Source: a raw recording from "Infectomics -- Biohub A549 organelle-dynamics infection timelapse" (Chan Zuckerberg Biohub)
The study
Live A549 human lung adenocarcinoma cells carrying a fluorescent organelle reporter and a viral-infection sensor are filmed by light-sheet fluorescence and label-free phase, with or without virus. With this marker the archive lists nine Zika fields (well B1, MOI 5) and nine uninfected fields (well A1).

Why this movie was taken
It is one Zika field from a collection made to follow organelles and cell state during infection; it was not selected for its content. Top panel: green, SEC61B (endoplasmic reticulum); magenta, mCherry infection sensor. From general knowledge, not the record, such sensors are anchored in the endoplasmic reticulum and move into the nucleus if the viral protease cuts them. Bottom panel: phase, same field, one plane. 0.186 µm per pixel; 55 frames, 30 min apart, 3 to 30 h after infection (taking the archive's 'hours post perturbation' as the first frame). Virus was added before filming. Fluorescence is a projection that may not span the whole cell depth, at fixed contrast with gamma 0.7; the brightest parts can saturate. Bleaching, drift and focus are uncorrected. Fields of one well may overlap, so they are not independent replicates.

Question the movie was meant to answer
Do the endoplasmic reticulum signal, the sensor's location and cell shape change after exposure to Zika virus, and if so when and in which cells?

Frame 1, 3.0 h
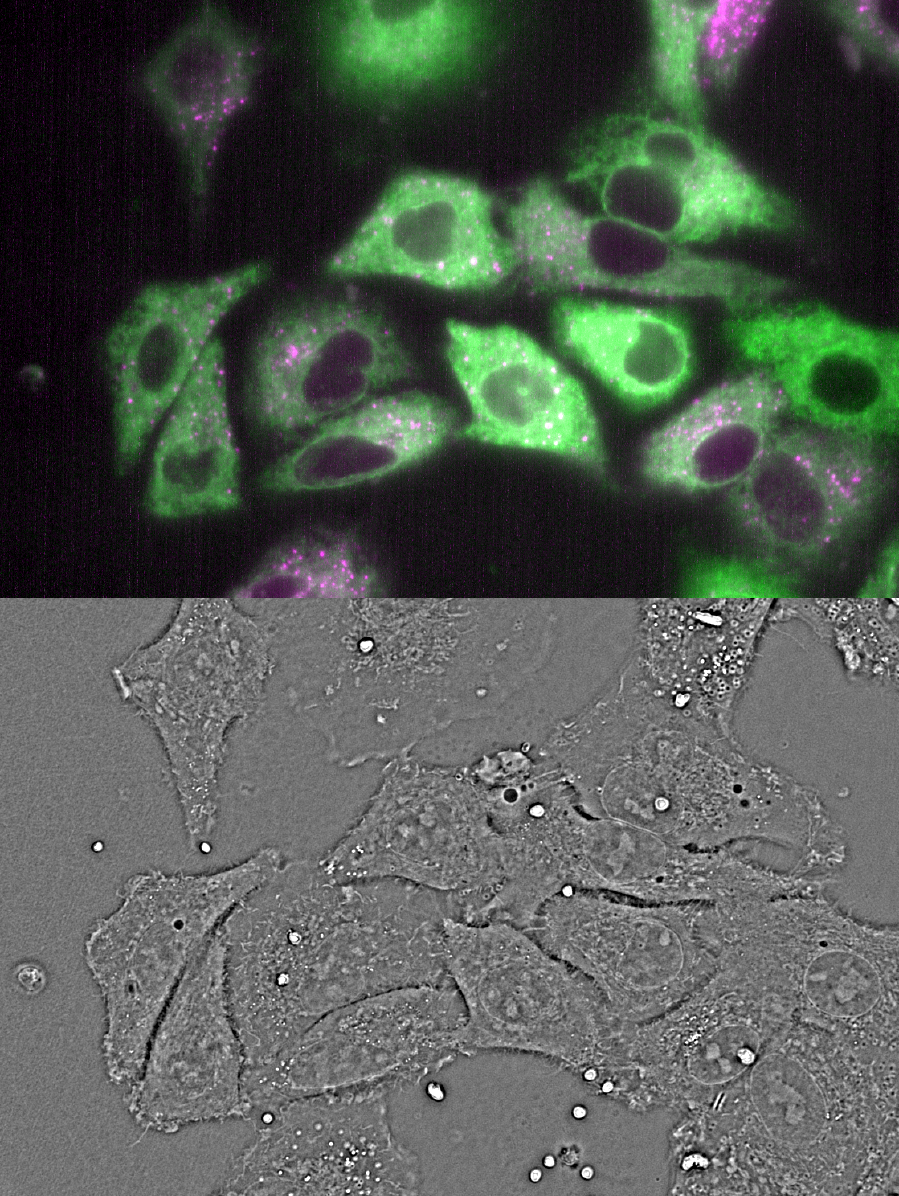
These A549 cells carry the machinery Zika depends on. The endoplasmic reticulum (ER) is continuous with the nuclear envelope, and SEC61B belongs to the translocon that threads new proteins into its membrane. From other work, Zika's RNA genome is translated there into one polyprotein, which host proteases and viral NS2B-NS3 cut apart, and replication then proceeds in pockets of remodelled ER. The sensor should report that protease by releasing mCherry into the nucleus, so the experiment asks which cells reach that stage, when, and what happens to their ER and shape.

At 3 h most cells look healthy: they are flat and spread, touching along thin borders, with clear nucleoli in phase. Several nuclei are already indented or lobed, and a few cells already hold small dark vacuoles, so neither feature alone can mark infection. SEC61B fills the cytoplasm and rims the nuclei. Its level differs greatly between neighbours, most likely from uneven reporter expression.

Most of the sensor forms a diffuse cytoplasmic signal with faint nuclear rims, as an ER anchor predicts. Bright puncta add roughly a tenth of the signal; these may be aggregates or lysosomes, where mCherry resists degradation. Nuclei hold only a faint mCherry haze, dimmer than the cytoplasm, as in uninfected fields. The SEC61B-richest cell has almost no sensor. Infection is not yet evident, though virus may already have entered.

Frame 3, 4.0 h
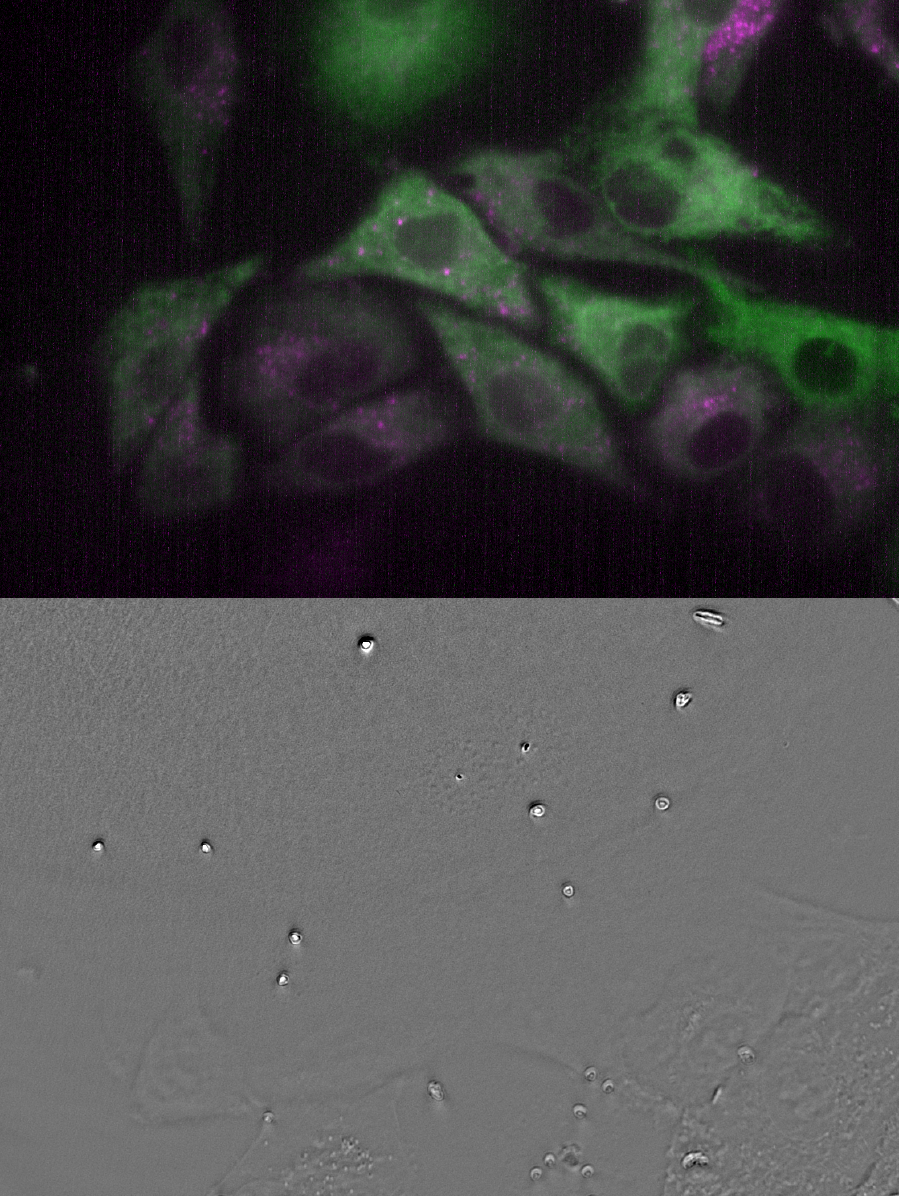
The cells are still crawling and reshaping as healthy A549 cells do, with no sign yet that viral protease is at work. By 3.5 h the central SEC61B-rich cell has stretched from a compact shape into a spindle, drawing out a tip at each end and keeping that form at 4 h. Actin-driven protrusion against anchored adhesions would do this within half an hour, and its ER spreads along with the cytoplasm.

The sensor stays cytoplasmic, as haze and puncta, and no nucleus gains mCherry. In one cell the puncta gather beside the nucleus, perhaps through lysosome transport toward the centrosome.

The sharp dimming of SEC61B and sensor at 4 h is not ER loss: both fade together while phase detail vanishes across most of the field, as a focus shift would cause.

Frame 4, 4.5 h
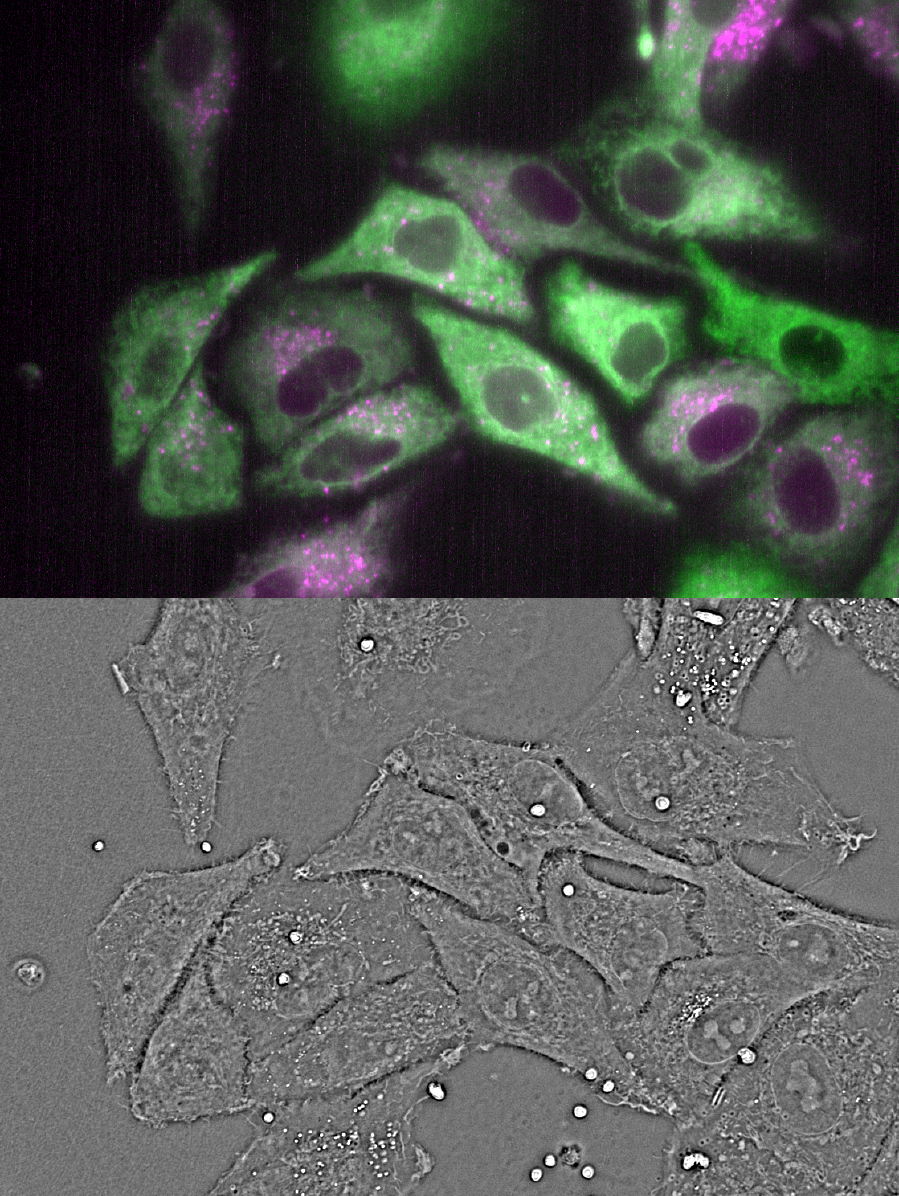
The cells' ER is intact, and viral protease activity is still not evident. SEC61B regains its cytoplasmic texture and nuclear rims just as membranes and nucleoli sharpen in phase, which confirms that the 4 h dimming was focus. The central spindle cell keeps its form and its neighbours stay spread, so no rounding or ER collapse has begun.

Several SEC61B-poor cells show mCherry haze in their nuclei, but it resembles the 3 h haze and the sensor remains strongest in cytoplasmic puncta. I read it as baseline, made more obvious by the weak SEC61B signal there.

In several cells, the puncta occupy the same perinuclear regions as refractile granules in phase. This favours a lysosome-rich zone over random aggregates, though lipid droplets could also make those granules.

The small SEC61B spot in the spindle cell's nucleus, present since 3 h and also weakly sensor-positive, is sharp again. It is probably an ER-lined infolding of the nuclear envelope, not a product of infection.

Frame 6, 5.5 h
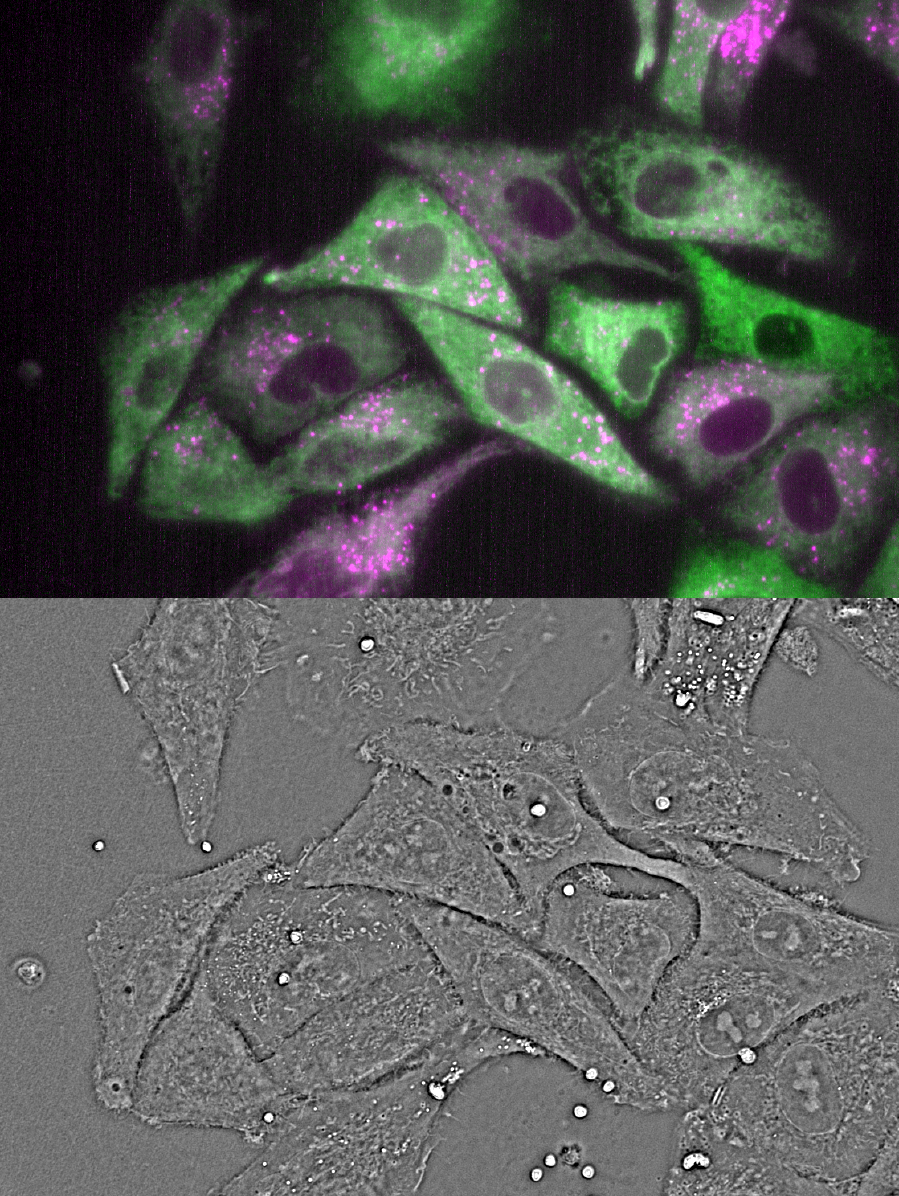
The cells are still migrating and deforming, while the sensor gives no sign of viral protease. By 5 h the SEC61B-poor cell at the lower edge has sent a long, tapered process along the gap toward the spindle cell, and it persists at 5.5 h. This is probably actin-driven protrusion stabilised by adhesions, with ER and sensor carried into it.

The compact SEC61B-rich cell's nucleus goes from nearly oval to deeply notched by 5 h and stays so. Its SEC61B rim follows the notch, so the envelope is folding, not breaking. Cytoskeletal pressure or a thinned lamina could do this; a replication site pressing on it is possible but unsupported.

Sensor puncta look larger and brighter in the spindle cell and its triangular neighbour, clustering toward one end. Lysosomal accumulation or vesicle fusion would fit, though focus may contribute. Nuclear mCherry stays at its earlier haze, so protease release is still not evident.

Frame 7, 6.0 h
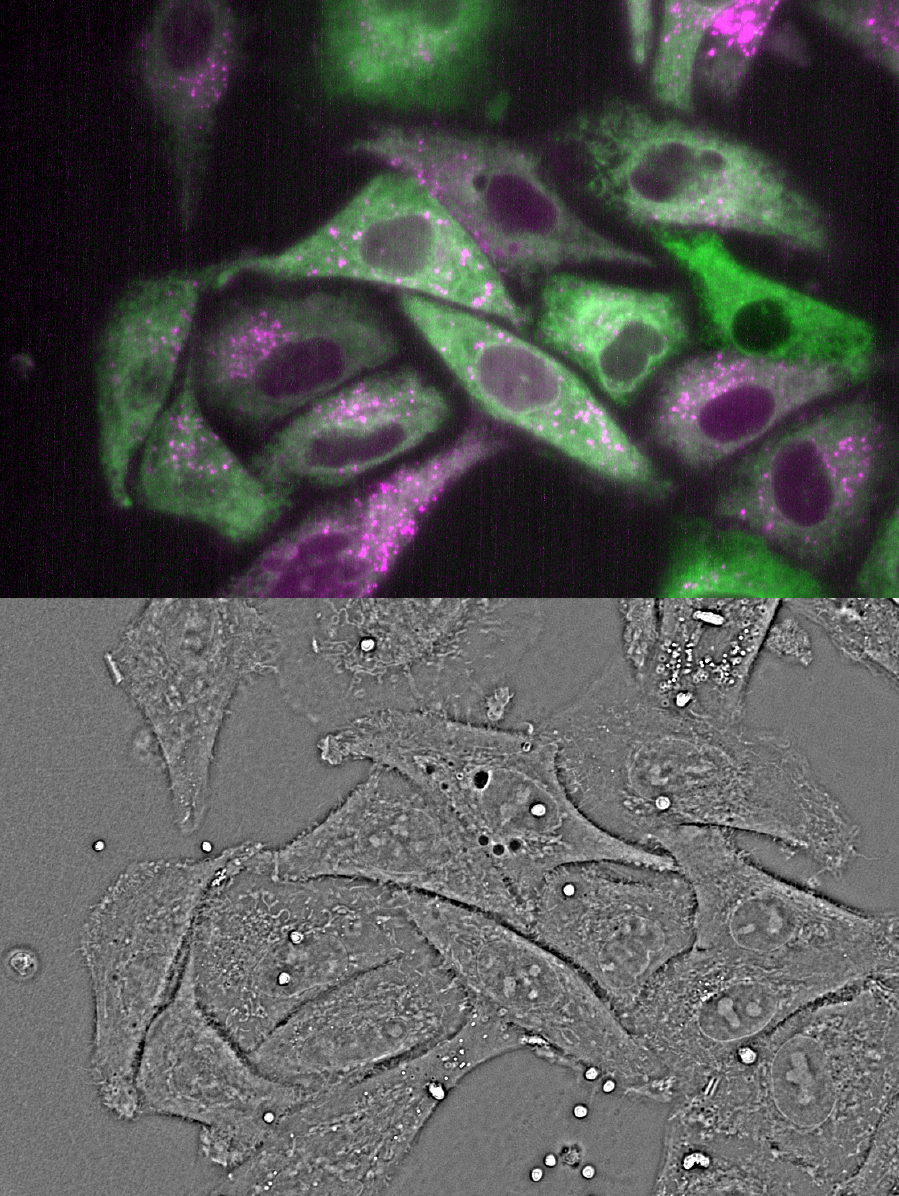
The nuclei are proving pliable rather than damaged. In the compact SEC61B-rich cell, the deep notch has relaxed into a shallower, two-lobed outline with its SEC61B rim still present, and the cleft nucleus of a SEC61B-poor cell to the left now looks smoother. Shifting cytoskeletal load would do this, although rotation or focus could contribute. Such quick reversal weakens the idea of a replication site pressing on the nucleus.

The SEC61B-poor cell above the triangular cell has a larger dark vacuole in phase, matching a hole in its ER beside the nucleus. Without a distinct SEC61B rim, it is more likely a macropinosome or swollen endosome than dilated ER. Smaller vacuoles on the nucleus's other side hold diffuse mCherry, suggesting that some are endolysosomal. This cell already held vacuoles at 3 h, so they do not establish a viral effect.

The spindle cell's nuclear mCherry is unchanged since the first frames; it only stands out more as the SEC61B signal weakens.

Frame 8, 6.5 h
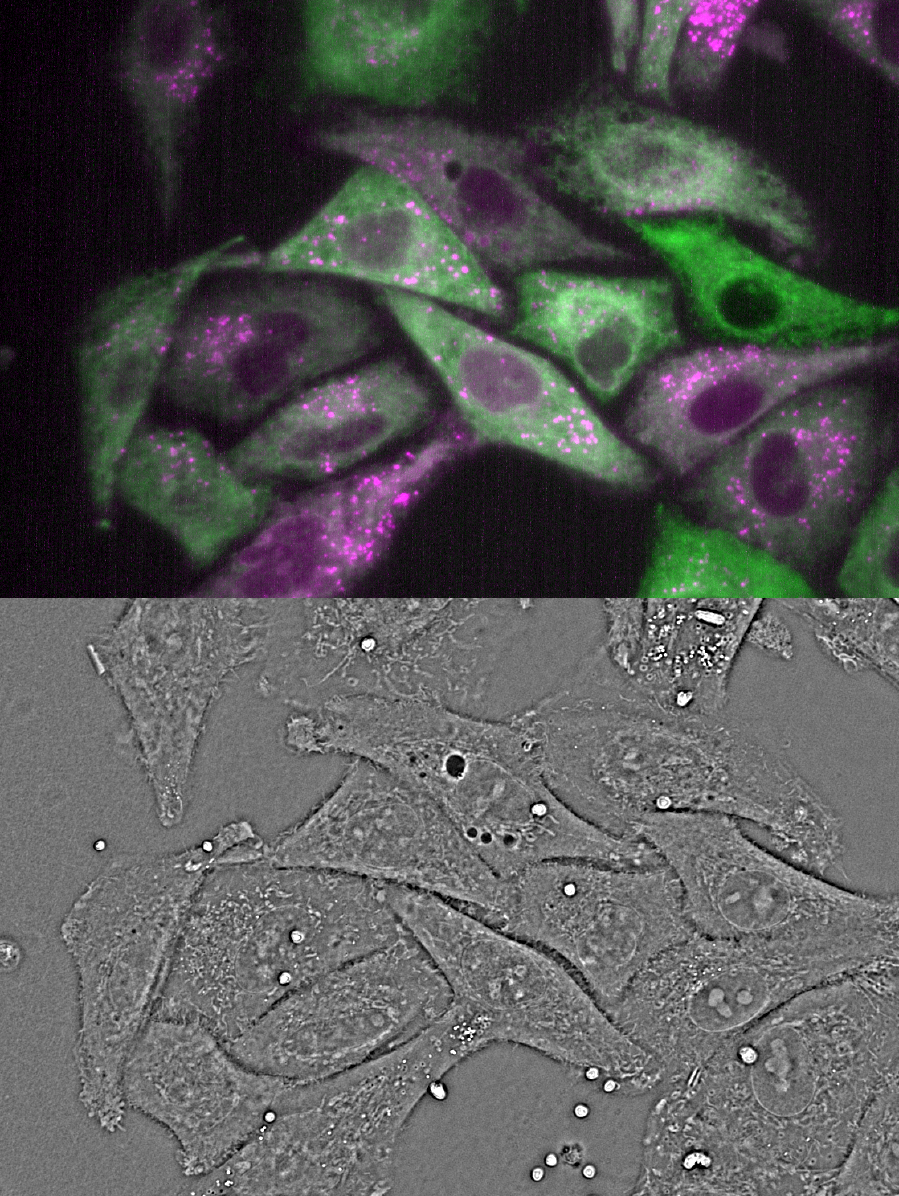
The cells keep remodelling their edges while their ER stays intact, and protease release is still not evident. The compact SEC61B-rich cell has drawn out sharper corners, probably where its cortex pulls against adhesions. Its nucleus becomes less notched and tapers to a small tip at one end, its SEC61B rim intact, which further supports reversible deformation.

In the spindle cell, rounded sensor puncta are packed more tightly in the cytoplasm to one side of the nucleus, as clustering or fusing lysosomes would do. Its nucleus looks richer in mCherry than the triangular cell's, but it has been so since 3 h and has not risen; a cell that expresses more sensor would look this way.

The large vacuole persists beside its neighbour's nucleus, and the smaller vacuoles still hold mCherry. Macropinosomes often shrink or mature within tens of minutes, so persistence leans toward a swollen endolysosome.

The upper-right cell's blurred nuclear outline is probably focus, since phase still shows its nucleus.

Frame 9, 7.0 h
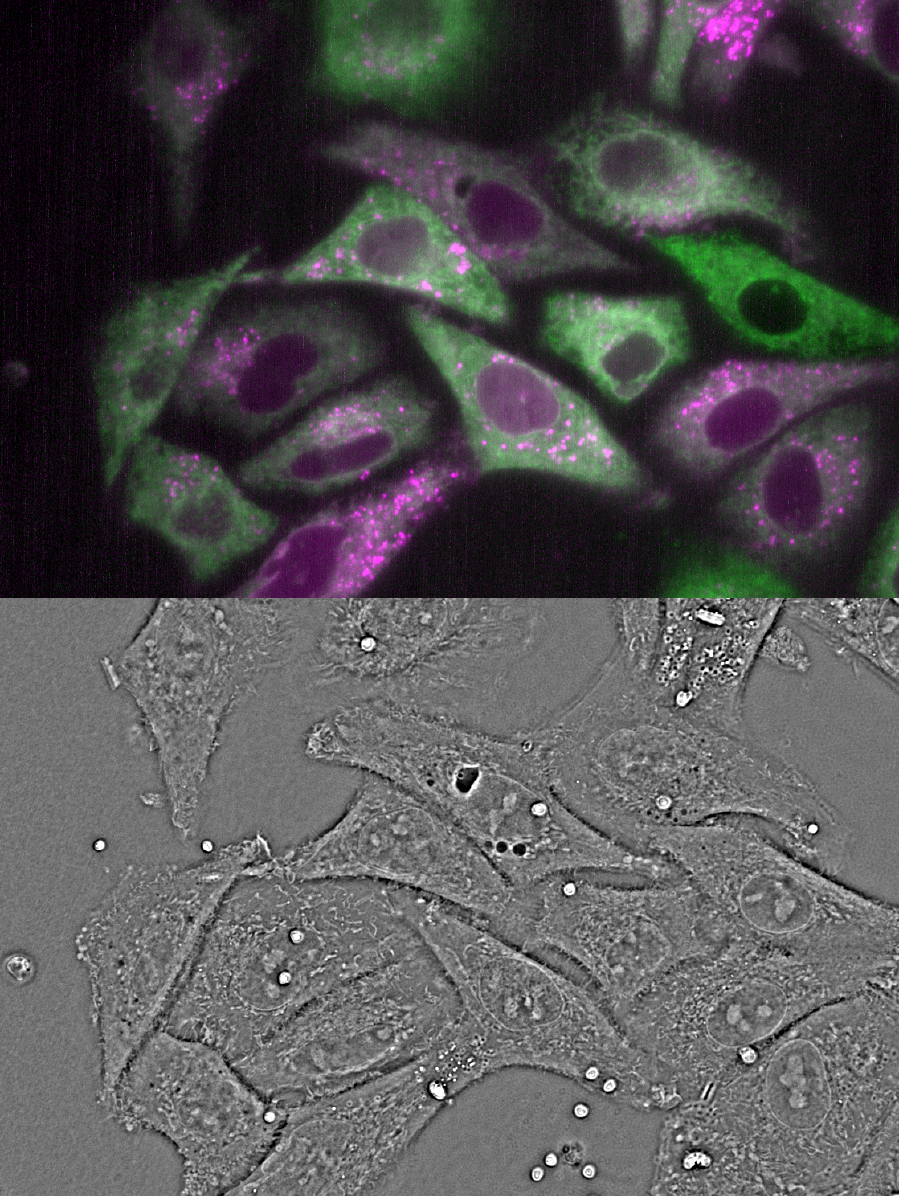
The cells are rearranging their endosomes and lysosomes, while protease release remains unproven. In the triangular cell, scattered sensor puncta have gathered into a few large clumps beside the nucleus, whereas the spindle cell's packed group has loosened and spread along the nucleus's lower flank. Opposite changes in neighbours fit ordinary motor-driven transport, perhaps with lysosome fusion, better than a shared viral response.

The vacuolated cell's large vacuole has turned from round to angular and its hole in the ER is smaller; fewer small vacuoles show in phase. Fluid loss or membrane exchange could do this, though focus may hide some.

The compact cell's nucleus keeps a small lobe at its tip, set off by a SEC61B-lined fold.

Many nuclei, including the upper-right cell's, sharpen together and show mCherry haze more clearly. That points to focus; the spindle cell's nuclear mCherry is unchanged.

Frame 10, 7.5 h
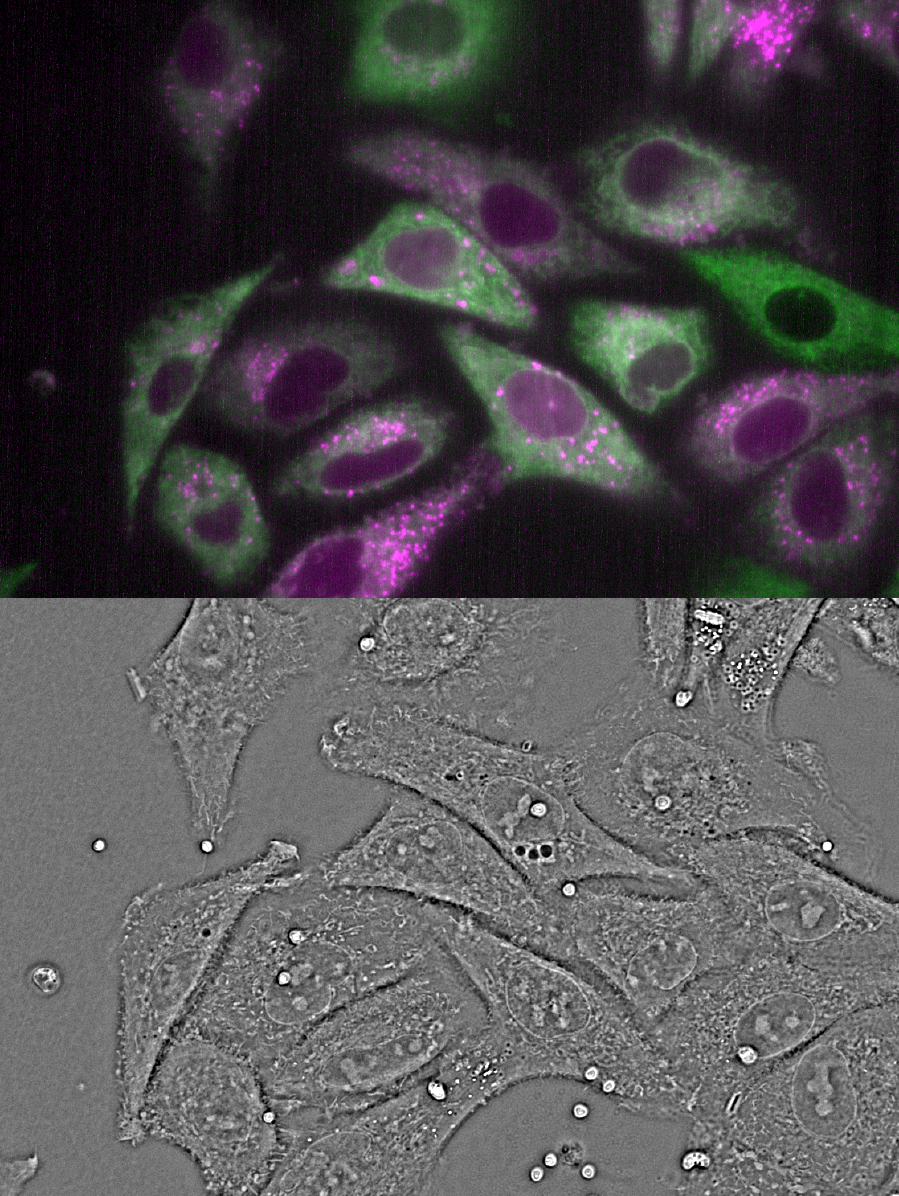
The vacuolated cell has resolved its largest compartment: the vacuole beside its nucleus is gone from phase, and ER signal fills the former hole. Together with its earlier shrinkage, this fits fluid loss, fragmentation or fusion with the plasma membrane. Three small vacuoles now sit across the nucleus where two were clear, but their origin is unknown. Such reversibility argues against progressive, virus-driven vacuolation in this cell.

The triangular cell has withdrawn the slender process reaching its left neighbour, probably by releasing an adhesion and contracting. Its sensor clumps have also dispersed along the cytoplasm, so they were loose clusters rather than stably fused lysosomes. The lower-left cell has drawn in its corners and become rounder while keeping its ER; ordinary retraction is likeliest.

The compact cell's nuclear lobe is more sharply set off, its SEC61B rim intact. No nucleus shows a convincing mCherry rise, so protease release remains undetected. The shared displacement is stage drift, not coordinated migration.

